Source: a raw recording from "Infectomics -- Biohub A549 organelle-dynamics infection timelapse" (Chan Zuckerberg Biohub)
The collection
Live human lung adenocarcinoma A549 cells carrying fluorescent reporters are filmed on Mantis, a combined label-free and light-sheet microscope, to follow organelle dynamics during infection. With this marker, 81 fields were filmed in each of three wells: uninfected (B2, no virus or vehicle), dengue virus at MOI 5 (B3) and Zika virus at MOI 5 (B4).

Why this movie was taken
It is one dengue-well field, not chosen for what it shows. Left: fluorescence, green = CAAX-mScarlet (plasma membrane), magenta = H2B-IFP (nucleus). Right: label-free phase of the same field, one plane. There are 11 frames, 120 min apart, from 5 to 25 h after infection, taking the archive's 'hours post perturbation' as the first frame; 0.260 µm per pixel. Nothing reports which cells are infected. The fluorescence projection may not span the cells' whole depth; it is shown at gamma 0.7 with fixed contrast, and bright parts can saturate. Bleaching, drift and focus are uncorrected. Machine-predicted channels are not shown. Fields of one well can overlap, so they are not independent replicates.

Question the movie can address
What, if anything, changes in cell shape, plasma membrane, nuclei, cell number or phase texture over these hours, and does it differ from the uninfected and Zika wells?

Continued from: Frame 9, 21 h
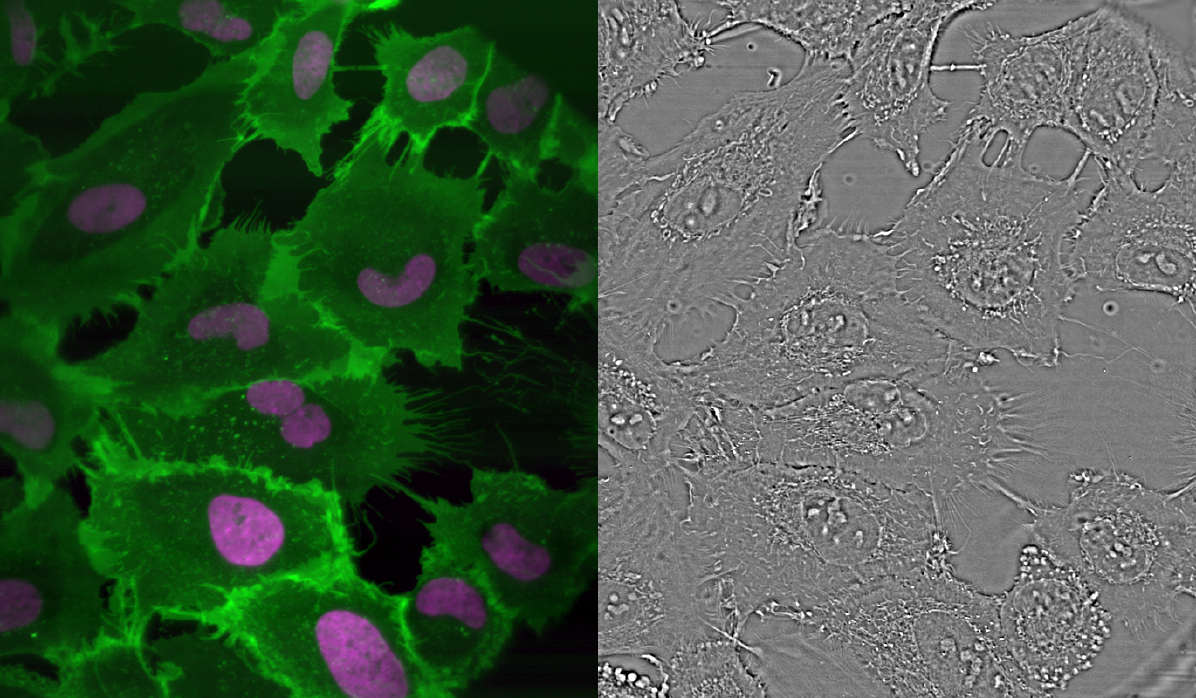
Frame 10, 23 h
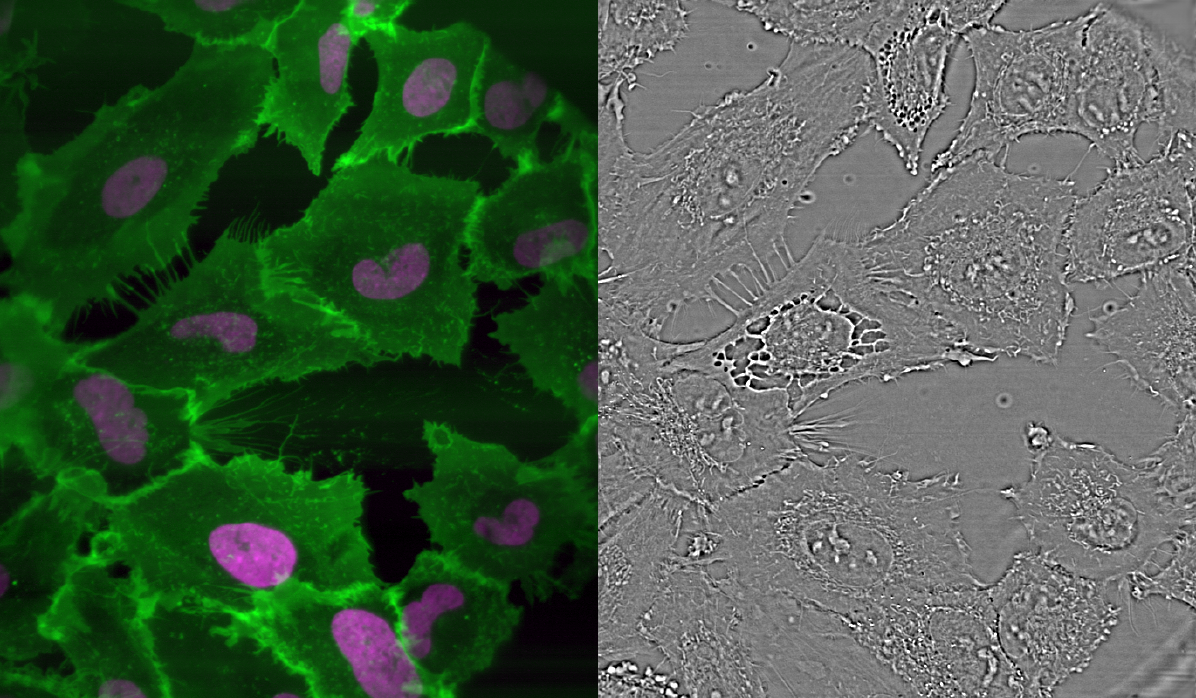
Two cells develop extensive cytoplasmic vacuolation, the first abrupt change in internal organisation here. In phase, large, smooth-walled compartments now pack around the nucleus of the central cell's left neighbour and fill much of the left member of the upper pair; neither had them at 21 h. Both cells remain spread with intact nuclei, so this is not yet death. CAAX does not clearly outline the compartments, so swollen ER or endolysosomes seem likelier than fresh macropinosomes, though the projection could miss their membranes. Zika virus is known to cause ER-derived vacuoles that end in paraptosis-like death [PMC6971992], and no cell in three uninfected fields shows such compartments by this time. A dengue effect is therefore plausible, but other stress could do this.

The upper pair has lost its straight strand, probably by abscission. The punctate cell moves a further 46 µm leftward in two hours, leaving long retraction fibres and CAAX-positive membrane fragments on the substrate. Its nucleus is again one elongated, indented body, favouring a reversible fold. The lower-right cells smooth their blebbed edges, while their nuclei bend further.

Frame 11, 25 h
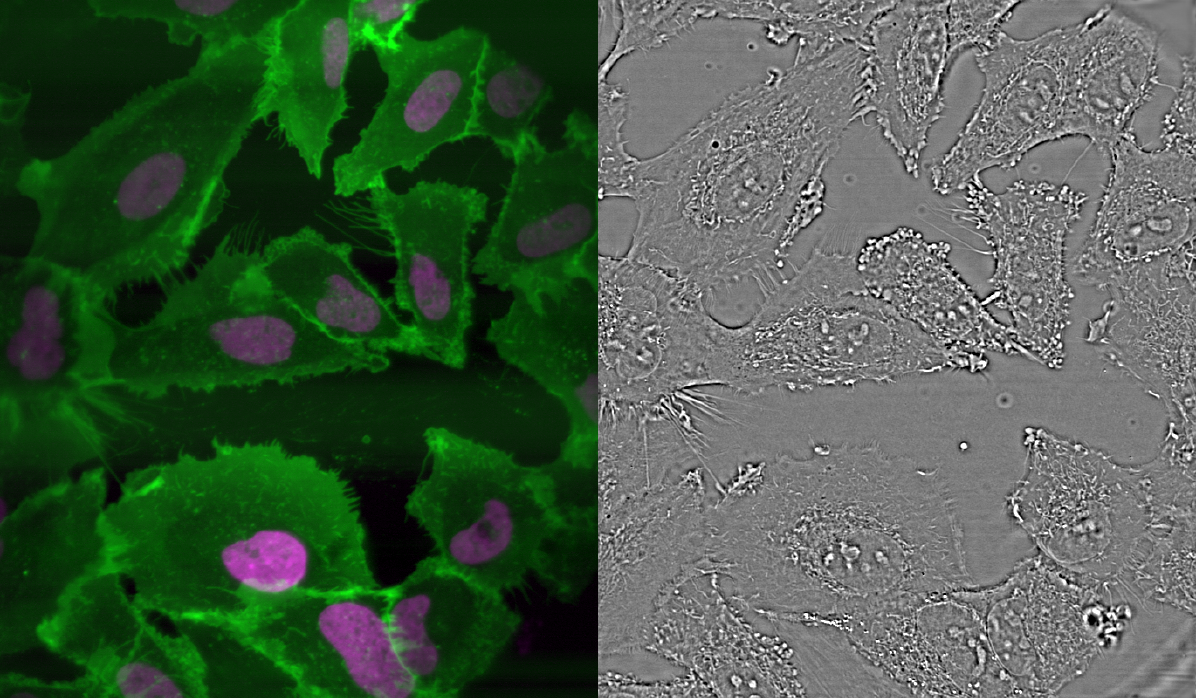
The vacuolation reverses: both affected cells lose their large compartments within two hours, while staying spread with intact nuclei. Progressive, paraptosis-like damage is therefore unlikely in these two cells. Transient swelling of ER, endolysosomes or macropinosomes that shrank or fused away fits better, although one phase plane could miss remnants. The left neighbour's bent nucleus also rounds out, again favouring reversible force over a fixed viral indentation.

The central cell has probably divided. Two smaller cells with separate H2B nuclei and beaded, probably blebbing edges occupy its place, one overlapping the left neighbour. A short, thick bridge of about 5 µm between them fits late cytokinesis; mitosis itself was missed.

The cell at the left edge, probably the punctate cell, retreats further left, its retraction fibres shortening, while the strongest CAAX cell spreads a smoother fan. A refractile cluster beside the lower-right cells may be dead-cell debris, but its source is unseen. By 25 h this field shows motility, proliferation and reversible vacuolation without clear cell loss. Honeycomb vacuoles like those at 23 h also appear in one cell of a second dengue field at 25 h, and dark vacuoles in the Zika field at 23 to 25 h, but in none of three uninfected fields, so a link to infection is possible but unproven.

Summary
These A549 cells form a loose epithelial sheet in which actin-driven protrusion, adhesion turnover and membrane trafficking continually reshape edges and contacts. From 5 to 9 h they ruffled, spread and exchanged neighbours. At 11 h one cell rounded up, and it was gone as a sphere by 13 h, its fate untraced. The sheet tightened through 15 h, then reopened as the punctate cell crawled right (17 h) and back left (19–25 h), leaving retraction fibres and, by 25 h, a broad gap. The upper cell divided by 19 h: its daughters stayed joined by a bridge with a midbody-like node until at least 21 h. The central cell probably divided by 25 h and a lower-right cell possibly by 21 h, although mitosis was never caught. Nuclei bent, notched and often recovered, which favours passing mechanical forces, while nucleoli stayed visible. Two cells became vacuolated at 23 h and had cleared by 25 h. No followed cell was seen to die; small refractile or H2B-positive bodies were possible debris of unknown source.

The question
The movie answers this partly. Shape and membrane change throughout: compare the bridged sheet at 5 h, the tighter one at 15 h and the reopened one at 25 h. Nuclei deform without clear condensation or fragmentation: clearly indented or lobed outlines rise from about 3% of fully visible nuclei at 5–15 h to about 30% at 17–25 h. In three uninfected fields the late figure is about 3–18%, in a second dengue field 9–17%, and in one Zika field 24–33%, already similar early. These are the same ten or so cells seen repeatedly, so this is not a proven well effect. More nuclei are visible late, but migration across the borders mixes with division, and fields start at different densities, so proliferation cannot be compared. Phase texture changes most at 23 h and largely returns by 25 h. Honeycomb vacuoles recur in one cell of the second dengue field at 25 h and dark vacuoles in the Zika field at 23–25 h, but in none of the three uninfected fields. Blebbing, refractile cells, probably dying, appear late in the second dengue field; fragmented H2B also occurs in an uninfected field, so cell death alone does not separate the wells. Late vacuolation is the best candidate difference, but a handful of fields from one well each, with no infection marker, cannot establish it; that needs scoring of many fields, ideally from replicate wells.

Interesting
1. Reversible vacuolation. Two separated cells filled with large compartments at 23 h and lost them by 25 h. This could be swelling of ER, endolysosomes or macropinosomes, or a transient infection response, which the other fields make plausible. I am fairly sure it happened and unsure of the cause. Faster imaging with dextran, LAMP1 and ER markers, then staining for NS3 or dsRNA, would test it.

2. Nuclear folding during turning. The punctate cell's nucleus became two-lobed at 19–21 h and single at 23 h; the left-edge nucleus at 25 h, probably the same one, looks lobed again. A cell at the upper right did much the same, two-lobed at 11–13 h and single but indented at 15 h. Migration forces, perhaps with low lamin A/C, could fold them. Confidence is moderate, because touching nuclei remain possible. Confocal stacks, lamin staining and myosin inhibition would help.

3. Membrane left behind. The punctate cell shed CAAX-positive fibres and fragments along its path (21–25 h), perhaps including migrasomes, which might carry viral material. The trails are clear; migrasomes and cargo are guesses. TSPAN4 labelling, dengue E staining and comparison with uninfected cells would test this.

